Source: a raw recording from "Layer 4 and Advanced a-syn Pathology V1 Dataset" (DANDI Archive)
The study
Alpha-synuclein preformed fibrils, which seed Lewy-like aggregates, were injected into mouse primary visual cortex (V1), and neuronal calcium was imaged there in vivo: layer 4 at 3-6 months after injection, and another mouse line at 11-13 months.

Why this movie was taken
It is one of many recordings collected to follow V1 activity, not chosen for its content. A live Scnn1a-Cre:GCaMP8s mouse was imaged by two-photon 4 months after injection; the file does not say whether it received fibrils or was a control. GCaMP8s, mainly in layer 4 excitatory neurons, brightens when they fire; it does not label aggregates. The run is labelled DG, read as drifting gratings; stimulus times are not stored. Left: fluorescence, fixed contrast. Right: same field, dF/F above each pixel's 30th percentile in this clip, 0% (black) to +85% (white); decreases are not shown, speckle is noise and embossed edges are motion. The clip is 59.6 s (150 frames, 0.4 s apart) from the middle of a longer run; each frame averages four raw frames taken at 10 Hz, so fast events are blurred. Frames were rigidly aligned and smoothed; bleaching was not corrected. Scale is not recorded; the picture may be rotated or mirrored.

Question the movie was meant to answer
Which cells in this V1 field change in calcium signal during the visual stimulation run, when, and how much?

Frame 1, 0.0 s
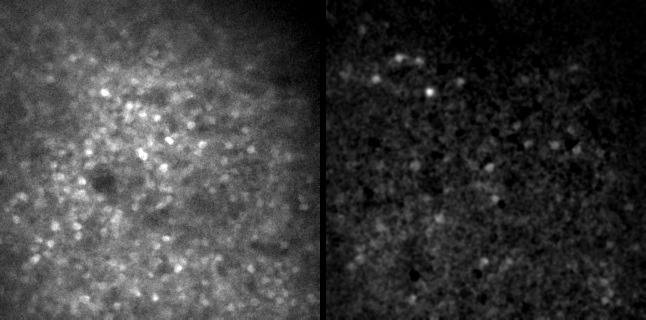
This is a population of neurons in the visual cortex of a live mouse, mainly layer 4 excitatory cells carrying GCaMP8s, which brightens when spikes let calcium into the cell. Layer 4 is a main entry point for thalamic input to V1, and from other work many V1 neurons respond selectively to the orientation and direction of drifting gratings, so different subsets should light up as the stimulus changes. The study asks whether alpha-synuclein pathology alters such activity; this mouse's treatment is unknown and aggregates are unlabelled.

At this moment activity is sparse. Dozens of somata stand out against hazy fluorescence, probably from neuropil and out-of-focus cells, while a large round gap in the labelling is probably a blood vessel passing through. Only one cell is strongly above its baseline, with a few moderately raised neighbours nearby and weaker ones scattered elsewhere. Bright resting fluorescence therefore does not by itself mean firing; it also depends on expression and focus. Several soma-sized spots are black in dF/F, so those cells sit at or below their own 30th percentile and are probably quieter now than for much of the clip. Without stimulus times, none of this activity can be assigned to a grating.

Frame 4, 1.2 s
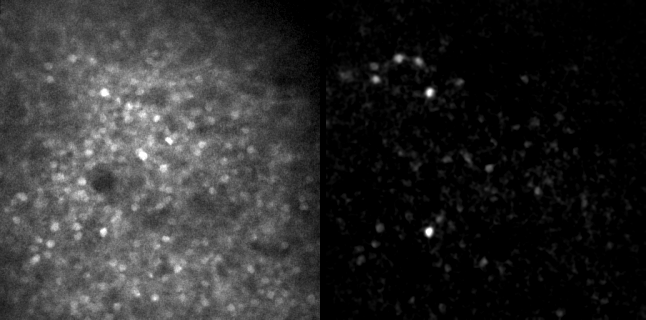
One neuron below the vessel gap fires abruptly: it is near baseline at 0.0 s and above the +85% display limit by 0.4 s, probably from a burst of spikes. Faint streaks beside its soma at that moment may be calcium in proximal dendrites. They fade by 0.8 s, while the soma stays bright and its footprint shrinks slightly, as expected if calcium is clearing, though further spikes could prolong it. A few other cells rise more weakly at 0.4 s and then fade.

Meanwhile the diffuse signal rises slightly at 0.4 s, then falls across the field by 1.2 s, probably because pooled activity in axons, dendrites and out-of-focus cells is subsiding. The vessel gap stays dark during the rise, which argues against stray light, but a small focus shift remains possible. The cluster active at the start stays raised through this decline, so its signal is cellular rather than background. Whether a grating drives either response is unknown.

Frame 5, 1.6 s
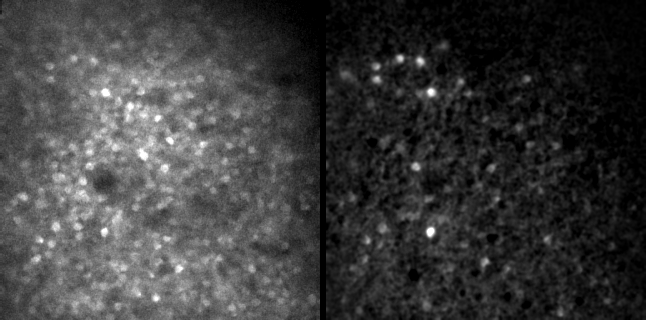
The diffuse signal rises again across the field, reversing the fall seen at 1.2 s, probably because pooled input and local activity have picked up in axons, dendrites and out-of-focus cells. Resting somata keep their contrast through this rise, so defocus explains little of it. The weak fluorescence over the vessel gap rises almost in proportion to its surroundings, as expected if labelled tissue above and below contributes, so the gap is no test of where this light comes from. Several soma-sized spots remain black, so those cells are at or below their own baseline while the neuropil around them brightens.

Against this background, a neuron bordering the vessel gap rises clearly from near baseline, and a small cell in the lower left brightens while its immediate neighbour does not, which points to cell-specific firing. The neuron below the gap is still above the display limit 1.2 s after its onset. Continued spiking probably sustains it, although slow clearance from a very large peak is possible. The upper cluster also stays active.

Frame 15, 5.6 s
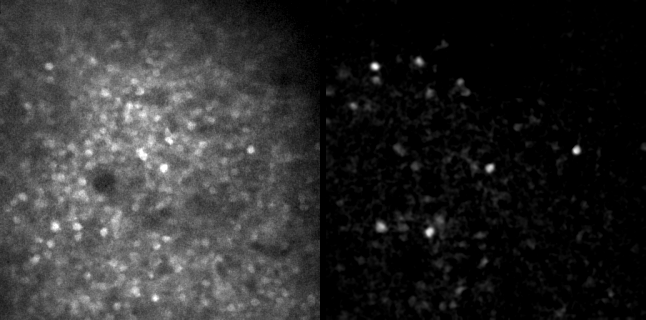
The active population grows and then thins, with members joining and leaving one by one. The number of clearly raised cells climbs from 7 at 1.2 s to 24 at 4.4 s, then falls to 11 by 5.6 s, as shared drive would produce, while the staggered timing suggests different stimulus preferences or inputs. The neuron bordering the vessel gap is at or near the display limit from about 2.4 to 3.6 s and close to baseline by 5.6 s. A neuron on the far-right side appears at 2.4 s and stays bright, a cell well to the right of the gap climbs gradually to about 4 s and holds, and a cell in the lower field is strong from 2.8 to 4.4 s, then fades. Within the upper cluster, two cells dim while two others brighten around 3.6-4.0 s, so its members fire separately.

The neuron below the gap is still bright 5 s after onset. Its neighbour's signal cleared in about 2 s, so repeated spiking is the likelier explanation.

Between 4.8 and 5.6 s the diffuse signal collapses field-wide while several somata stay raised and resting somata keep their contrast, so pooled neuropil activity has probably subsided.

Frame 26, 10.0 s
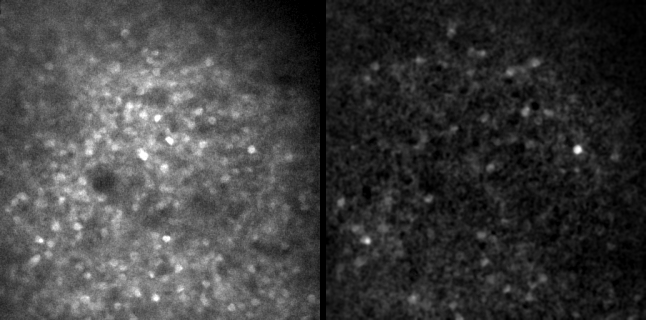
The set of cells active at 5.6 s winds down, and by 10.0 s a different set has replaced it. The neuron below the vessel gap, its neighbour to the left and the cell well to the right of the gap fade gradually through 9.2 s, and by 10.0 s all are weak. GCaMP8s usually clears within a fraction of a second once visual drive ends (median half-decay about 0.14 s in V1, PMC10060165), so this slow decline probably reflects tapering firing rather than calcium removal alone. A cell in the upper right jumps up at 8.0 s and lasts, so the handover is staggered.

By 10.0 s a small lower-left neuron is strongly raised, several upper-right cells are moderately raised, and the far-right neuron rebounds after dimming, probably a second bout of spiking. The diffuse signal also rises field-wide, suggesting renewed neuropil activity, while a few somata go black, one beside an active cell. Resting somata keep their contrast under this haze, so a focus shift is unlikely to be the main cause. A new grating could recruit such a set, but its timing is unknown.

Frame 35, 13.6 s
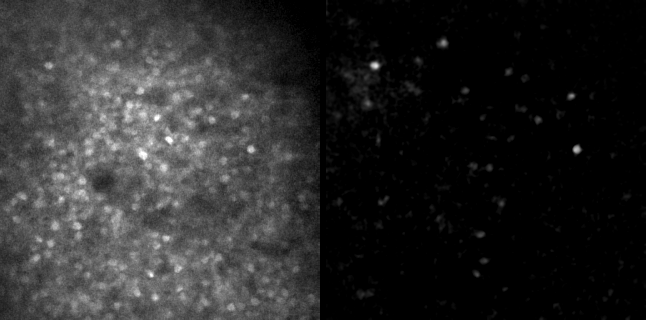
The active set turns over again, cell by cell, across a bout of tissue movement. The lower-left neuron bright at 10.0 s loses about 40% of its rise by 10.4 s and is near baseline by 10.8-11.2 s, a quick loss that supports the idea that longer signals need continued spiking. At 10.8 s the brain moves sharply within the imaging plane: somata are drawn out sideways and lose about 40% of their contrast, so dF/F there cannot be read as firing. Milder blur remains at 11.2 s and returns at 12.8 s.

A lower-field neuron builds to a strong signal by 11.2 s, and its close neighbour joins by 12.0 s. An upper-central cell lights up at 11.6 s and one above the far-right neuron at 12.0 s. A cell near the top peaks around 12.4 s, and an upper-left neuron that was active at 4-6 s returns at 12.8 s and stays strong at 13.6 s as most of the others weaken. These staggered onsets could reflect different preferences or inputs. The far-right neuron stays raised throughout, probably because it keeps firing.

By 13.6 s the diffuse signal has collapsed almost everywhere, sparing a faint upper-left patch, probably as pooled neuropil activity subsides. The movement at 10.8 s hardly changed this signal, so motion alone does not readily produce such swings.

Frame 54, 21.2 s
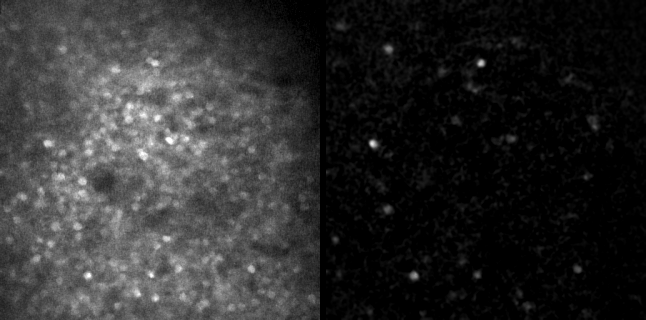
After a brief lull, the network recruits a largely new set of neurons. At 14.4 s few cells are raised, but between 15.2 and 16.0 s an upper-left cell, different from the one active at 13.6 s, a left-flank neuron, a right-flank neuron below the far-right one, a touching pair near the top and a lower-right neuron all become strong. A lower-field neuron already weakly active also strengthens. A lull followed by joint recruitment within about a second would fit a new grating, though a change in brain state could do the same. The far-right neuron's long bout ends, fading to near baseline by 21.2 s.

The touching pair shows how local the selectivity is: one cell dominates at 16.0 s, its partner by 17.6 s, and only the partner is clear from 20.0 s.

Somata and neuropil dip together at 18.0-18.4 s and recover by 20.0 s. Somata stay sharp through the dip, which suggests a shared fall in drive rather than a focus change. By 21.2 s the diffuse signal has fallen again, yet the left-flank neuron stays strong and a lower-left cell brightens, so their signals probably reflect their own firing.

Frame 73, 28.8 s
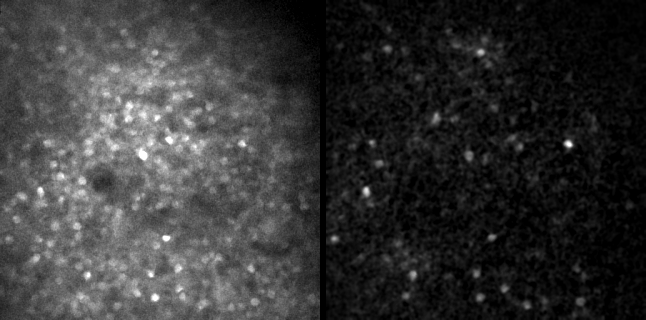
Activity keeps passing between small groups of cells, even among close neighbours. The top neuron left active at 21.2 s is joined by a cell just above it at 22.0 s; both are strong at 23.6 s and fade together by about 25.2-25.6 s. The upper cell alone then rebounds from 26.4 s, is strong by 27.6 s and remains raised at 28.8 s. Such neighbours probably share some input but have different preferences or thresholds.

Elsewhere, a lower-central neuron becomes strong at 22.8-23.6 s and weakens by 24.8 s, probably a short burst, while the left-flank neuron loses most of its signal. At 24.8 s several cells dim together, but motion distorts dF/F there, so a shared drop in firing is uncertain. By 25.6-26.4 s another left-side neuron is very bright, and it starts to decline by 28.8 s as a right-side neuron that has built up slowly since about 24.4 s becomes the strongest. The diffuse signal is only modestly above its 21.2 s low, so this turnover is mainly cell-specific; a grating change remains one possible driver.

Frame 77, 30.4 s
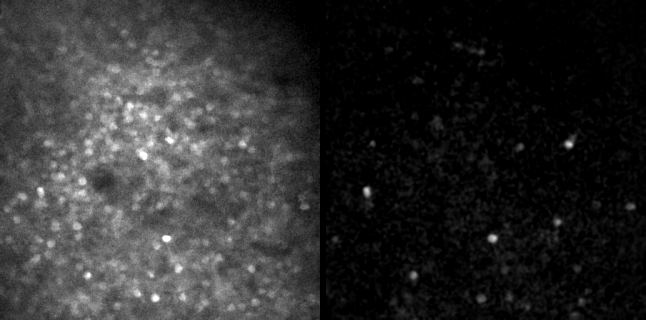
The network thins out again: most weakly active cells subside while a few neurons keep firing or start anew. The top neuron that rebounded at 27.6 s dims steadily and is faint by 30.4 s. Many of the weaker cells fade with it, and the diffuse signal falls mostly by 29.6 s, especially in the upper field. Pooled neuropil activity has probably dropped, though a focus shift or less overlying haze could contribute.

Several neurons go against that decline. The bright left-side neuron dips at 29.2 s and then recovers, so its earlier fall was not the end of its bout; it is probably still spiking. A lower-left cell peaks around 29.2-29.6 s, a right-flank cell emerges at 29.6 s and peaks at 30.0 s, and a lower-central neuron jumps to a strong signal at 30.4 s, probably from a fresh burst. The right-side neuron stays raised and gains a short extension, possibly a proximal dendrite or an adjoining cell.

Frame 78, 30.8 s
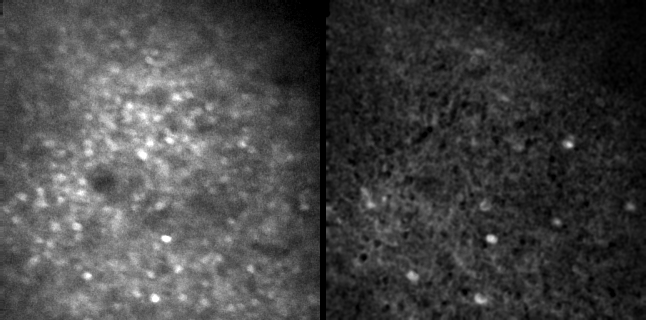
A sudden field-wide haze appears here without recruiting more neurons, while calcium passes from one left-side cell to the cell touching it. Within 0.4 s the diffuse signal rises by about 15%, yet the number of clearly raised somata does not increase. Arousal or locomotion can raise pooled neuropil activity in other work. Resting somata lose about 7% of their contrast and a crescent appears above the lower-central neuron, perhaps the rim of another cell, so a slight displacement probably contributes as well; the movie cannot separate the two.

The bright left-side neuron falls to about half its rise as a broader, dimmer cell just below it brightens about threefold, so the two together look like a smear. GCaMP8s clears fast enough for such a drop (median half-decay about 0.14 s in V1, PMC10060165), so its bout may be ending as its neighbour begins, although the slight displacement leaves this uncertain at this moment.

The lower-central, lower-left and right-side neurons remain strongly raised, so they are probably still active. A neuron near the lower edge brightens from moderate to strong, possibly from new spikes. The right-side neuron's short extension is lost, leaving its identity unresolved.

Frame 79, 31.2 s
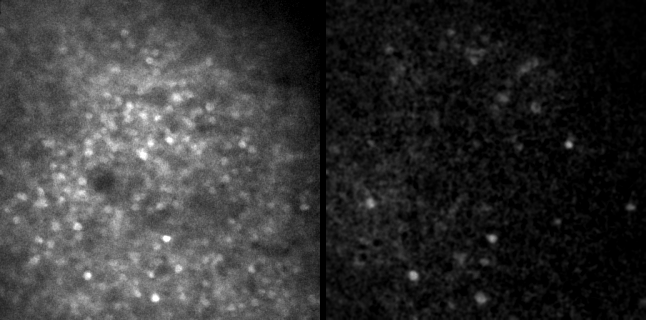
The haze drains while the left-side handover holds, so the cells' own activity can be read more confidently. The diffuse signal loses about two-thirds of its rise within 0.4 s, and the crescent above the lower-central neuron vanishes. Somata sharpen only slightly, so the fall may be subsiding pooled activity as well as a return from a small displacement.

The left-side neuron that dominated at 30.4 s keeps fading, while the broader cell directly below it stays clearly raised in place. Because both remain visible as separate cells with the haze mostly gone, the first one's calcium has probably cleared as its bout ended, and its neighbour is active in its own right.

The lower-left, lower-edge and right-side neurons remain raised, so their calcium signals outlast the disturbance. The lower-central neuron weakens, probably as its burst tapers, although the loss of haze also lowers somatic dF/F. Several upper-field cells and two just below the lower-central neuron now stand out moderately. They may be newly recruited, or already active and hidden by the haze.

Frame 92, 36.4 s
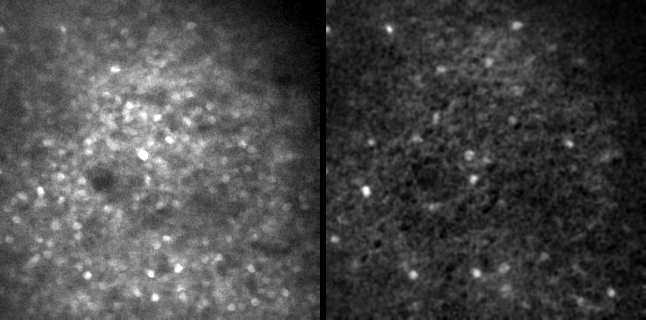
The network falls into its quietest stretch so far, then recruits many cells together. The lower-edge neuron stays strong until 32.8 s and is nearly silent by 33.6 s, while the dim left-side cell and the lower-central neuron also fade, probably as their bouts end. The lower-left neuron dims, rebounds briefly around 32.8 s and is weak by 34.0 s. A left-flank cell rises on its own, peaking at 33.2 s and again at 34.8 s, and a lower-right cell appears at 35.6 s while the diffuse signal is very low, so both probably fire independently of any field-wide change.

Clearly raised cells then go from one at 35.6 s to eight at 36.0 s and about fifteen at 36.4 s, as the diffuse signal climbs by about 20%. Somata keep their contrast and a faint vertical process below the vessel gap stays as distinct as before, so this is probably shared recruitment with pooled neuropil activity rather than a change of focus. It includes the left-side neuron that was bright until 30.4 s and now starts a new bout, a cell near the upper-left edge, another at the upper margin, a lower-field neuron and the lower-right cell. A grating change or arousal could provide the drive.

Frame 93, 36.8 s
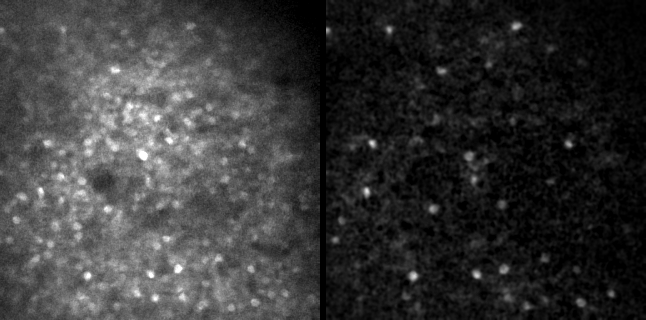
The haze of 36.4 s drains while most of the newly recruited neurons stay raised, so the surge leaves a scattered active set behind it. The diffuse signal loses more than half of its rise within 0.4 s, with no change in how sharply resting somata stand out. Pooled neuropil activity is therefore the likelier source of the haze, subsiding faster than the calcium in the most active cells.

About fifteen cells are still clearly raised. The left-side neuron and the upper-left cell dim but stay strong, the lower-field neuron holds, and a cell near the upper margin brightens a little further. A left-flank neuron above the left-side one also strengthens against the falling background, and a small neuron just below the vessel gap, first visible at 36.4 s, becomes clearer, so new spikes are probable in both. The lower-right cell fades while a separate neighbour that joined it at 36.4 s holds, so activity still differs between nearby cells.

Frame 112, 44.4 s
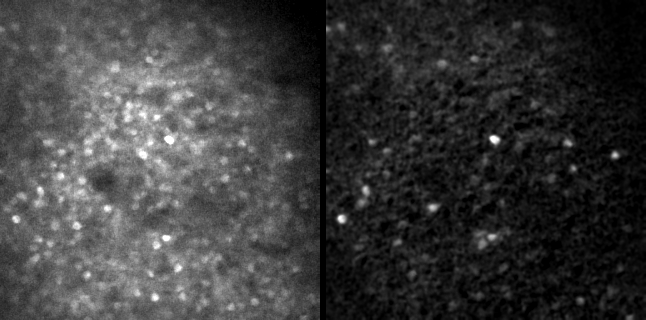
The network thins out again, then a few neurons restart at different times. Most cells raised at 36.8 s dim by 38.0 s as the diffuse signal drops further. The left-side neuron stays raised for nearly the whole interval, probably because it keeps spiking. A neuron near the left edge lights up at 40.8 s and stays raised after that frame's diffuse signal collapses, which supports real firing. A right-side neuron and a lower-right neuron also come and go between 38 and 43 s.

A lower-central neuron becomes strong at 42.4-42.8 s. By 44.4 s it weakens while its close neighbour rises, and a central neuron goes from near baseline at 43.6 s to past the display limit at 44.4 s, probably a large burst. A right-edge neuron, moderately raised since about 38.8 s, becomes strong by 44.0 s. A small in-plane shift embosses dF/F at 44.4 s, so weaker changes, including renewed signal below the vessel gap, remain uncertain; so does any link to a grating.

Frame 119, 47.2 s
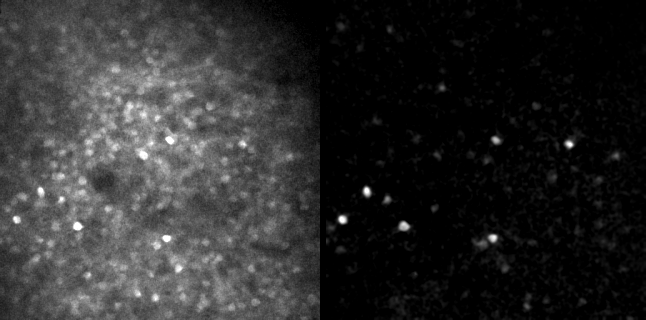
The network passes from a brief lull to a new scattered set of active neurons. By 45.2 s most cells raised at 44.4 s have weakened, leaving mainly the central bursting cell and the left-edge neuron strong. The left-side neuron, active earlier and weak by 45.2 s, starts another bout and is past the display limit by 46.4 s, as a right-side cell also strengthens. A lower-left neuron and one of the lower-central pair follow, strong by 46.8 s. This recruitment within about 1.5 s fits shared input, perhaps a new grating, reaching cells with different thresholds or preferences.

The diffuse signal collapses at 47.2 s, yet these somata stay bright, so they are probably firing. The central cell dips with the background at 47.2 s, about 3 s after its onset; its own spiking may have slackened, although lost haze accounts for part of the drop.

The signal below the vessel gap stays soma-shaped and fades over about 1-2 s, so it was probably real calcium.

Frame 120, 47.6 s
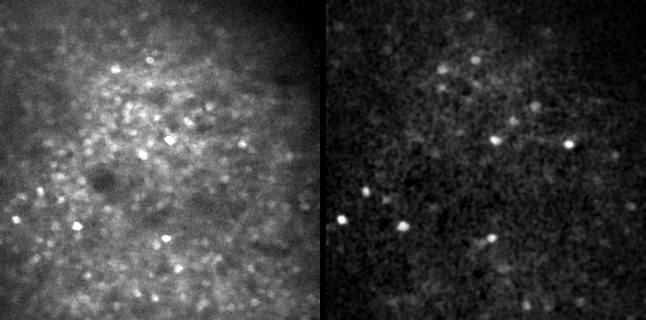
The upper part of the layer recruits a new group of neurons while most of the previous group stays active. Two upper-field neurons rise from near baseline to moderate signals within 0.4 s, and two cells between the central neuron and the right-side neuron strengthen. One upper cell shows a bright rim around a darker centre, as expected for a soma cut through its nucleus, from which GCaMP is usually largely excluded.

The diffuse signal rises across the field, most strongly in the upper part around the new cells, so pooled neuropil activity is probably increasing with them. The somata stay compact, in place and as sharp as before, which favours real firing over a change of depth. The left-side neuron dims against this rise, so its bout may be tapering, while the lower-central neuron holds.

The central neuron brightens again, so its bout continues. A new grating could drive this recruitment, but its timing is unknown.

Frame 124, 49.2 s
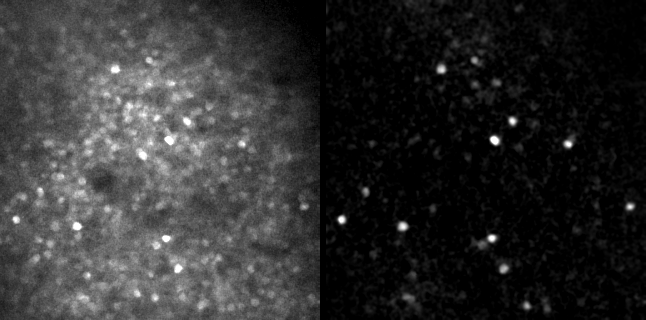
The upper-field recruitment that began at 47.6 s grows into a shared burst, then tapers cell by cell. Both upper neurons go from moderate to very bright by 48.0 s, probably through a volley of spikes, as clearly raised cells across the field reach about 21. The right one fades faster, while the left stays clearly raised at 49.2 s. Of the two cells near the central neuron, the closer becomes strong and persists while the other is nearly gone, so shared drive is still shaped by each cell's own inputs or threshold.

The diffuse signal peaks at 48.0 s and drains over about 0.8-1.2 s while somata stay compact, in place and equally sharp. This favours subsiding neuropil activity. Against that decline, a right-edge neuron, different from the one active at 44.4 s, becomes strong by 48.4 s, and a lower-field neuron that rose by 48.0 s holds its level to 49.2 s, so both are probably firing.

The left-side neuron keeps fading, but the lower-central one strengthens at 48.0 s and stays bright.

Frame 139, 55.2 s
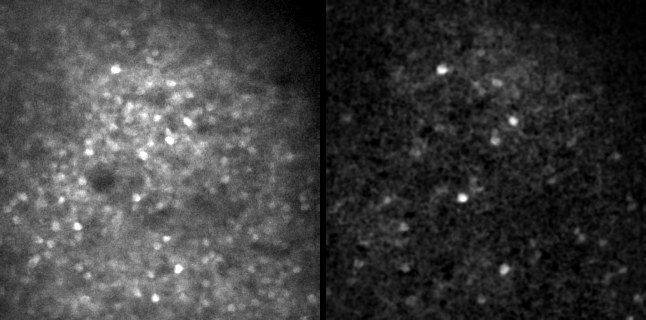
The network hands over from the group active at 49.2 s to a smaller set, as bouts end at different rates. The left-edge neuron loses more than half its signal by 50.4 s and is weak by 52.4 s. The central neuron stays at the display limit until about 50 s, fades over about 2 s and then lingers weakly, so its spiking probably tapers. The left-side neuron instead strengthens to 51.2 s, so its earlier fading was not the end of its firing, then loses most of its signal by 52.0 s. The lower-left, right-side and right-edge neurons weaken more gradually.

A neuron just right of the vessel gap appears at 51.2 s and is near the display limit by 51.6 s. It dips at 52.4 s and is strong again from 52.8 s through 55.2 s, probably through repeated or sustained spiking. A cell touching the central neuron joins at 52.0 s but is no longer distinct by 55.2 s. The central neuron's other neighbour dims, then rebounds sharply at 53.6 s, suggesting a second bout. A lower-edge neuron is moderately raised from 52.0 to 54.4 s.

At 55.2 s the diffuse signal rises field-wide while resting somata stay sharp. Upper-field and lower-field cells brighten with it, probably the start of a new shared recruitment.

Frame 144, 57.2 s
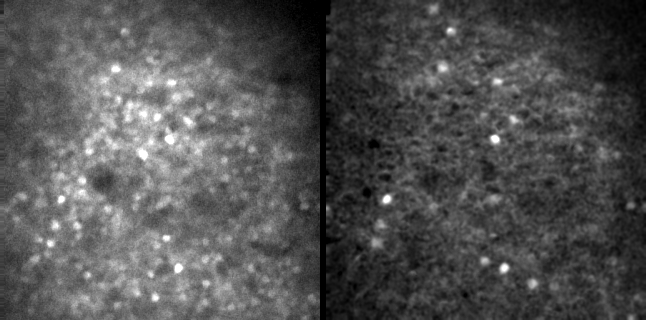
The network recruits a large group together at 55.6 s, when clearly raised cells jump from about 8 to 22, one of the largest shared events so far. The diffuse signal climbs with them and somata stay sharp, so pooled input and firing probably rise together. Upper-field neurons peak early and then taper, while the lower-field neuron dips at 56.4 s and recovers, possibly through renewed spiking.

Handover continues between neighbours: the central neuron, moderately raised at 55.2 s, jumps to a very strong signal at 55.6 s and holds it, as the cell to its upper right, strong first, fades by 56.8 s. A left-side neuron not prominent before also becomes strong by 55.6 s and persists, joined more weakly by a cell below it at 56.0 s. The neuron right of the vessel gap loses about half its signal by 56.4 s and keeps fading, probably because its spiking stopped.

The diffuse signal stays high through 56.8 s, when somata blur slightly, and at 57.2 s it surges to its highest level so far while most somata regain contrast. Renewed neuropil activity probably contributes, but the slight movement just before leaves some doubt about newly bright cells near the top, lower left and lower right.

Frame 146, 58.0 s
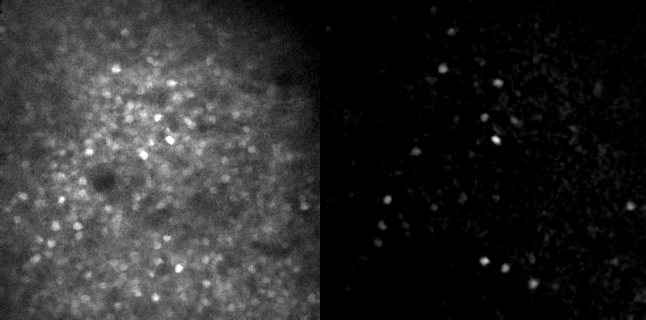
The haze clears and leaves a set of about ten neurons that still carry raised calcium. The diffuse signal eases at 57.6 s and then collapses by 58.0 s, while the number of clearly raised somata barely changes, so the haze and the firing of individual cells are largely separate. Somata blur mildly at 57.6 s and sharpen by 58.0 s, so a small movement accompanies the change, but subsiding neuropil activity probably explains much of the fall.

Of the cells left uncertain at 57.2 s, the lower-right one stays clearly raised, so it was probably firing. The top and lower-left cells shrink to weak signals and remain ambiguous.

Against the falling background, a neuron just above the vessel gap is brightest at 57.6 s and still visible at 58.0 s, while the right-edge neuron and a cell to the central neuron's upper left strengthen, probably through new spikes, with better focus possibly helping. In the lower field, a neuron weak at 56.8 s becomes strong by 57.6 s as its brighter neighbour dims, another local handover. The central neuron stays strongest, more than 2 s after its jump, so it is probably still spiking.

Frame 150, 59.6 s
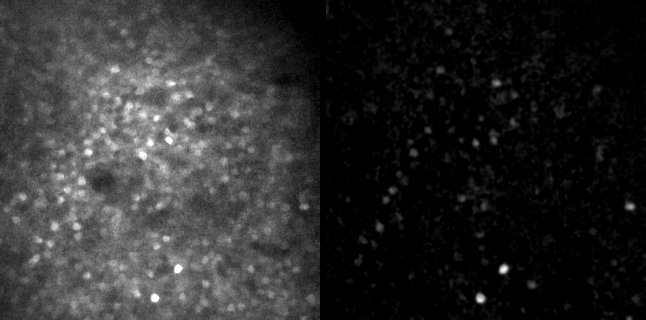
The clip ends with activity narrowing to a few neurons, mainly in the lower field, as most of the 58.0 s set winds down. The central neuron's long bout ends: it fades steadily and is weak by 59.6 s, probably as its spiking stops. The left-side, upper-left and lower-right cells also decline. The right-edge neuron runs against this, peaking at 59.2 s before it starts to fade.

In the lower-field pair, the cell that had just become strong fades to a weak signal by 58.8 s and is nearly silent by 59.2 s while its neighbour recovers to a very strong signal, so the handover noted at 58.0 s was brief and has reversed. A neuron near the lower edge, barely raised at 58.4-58.8 s, jumps by 59.2 s and is still brighter at 59.6 s, probably through a burst. Diffuse signal rises slightly to 59.2 s and then eases, yet both cells strengthen through that fall, which supports their own firing.

Across the clip, small shifting sets carry most of the activity, as differing preferences could produce. Without stimulus times or treatment, neither grating tuning nor pathology can be inferred.

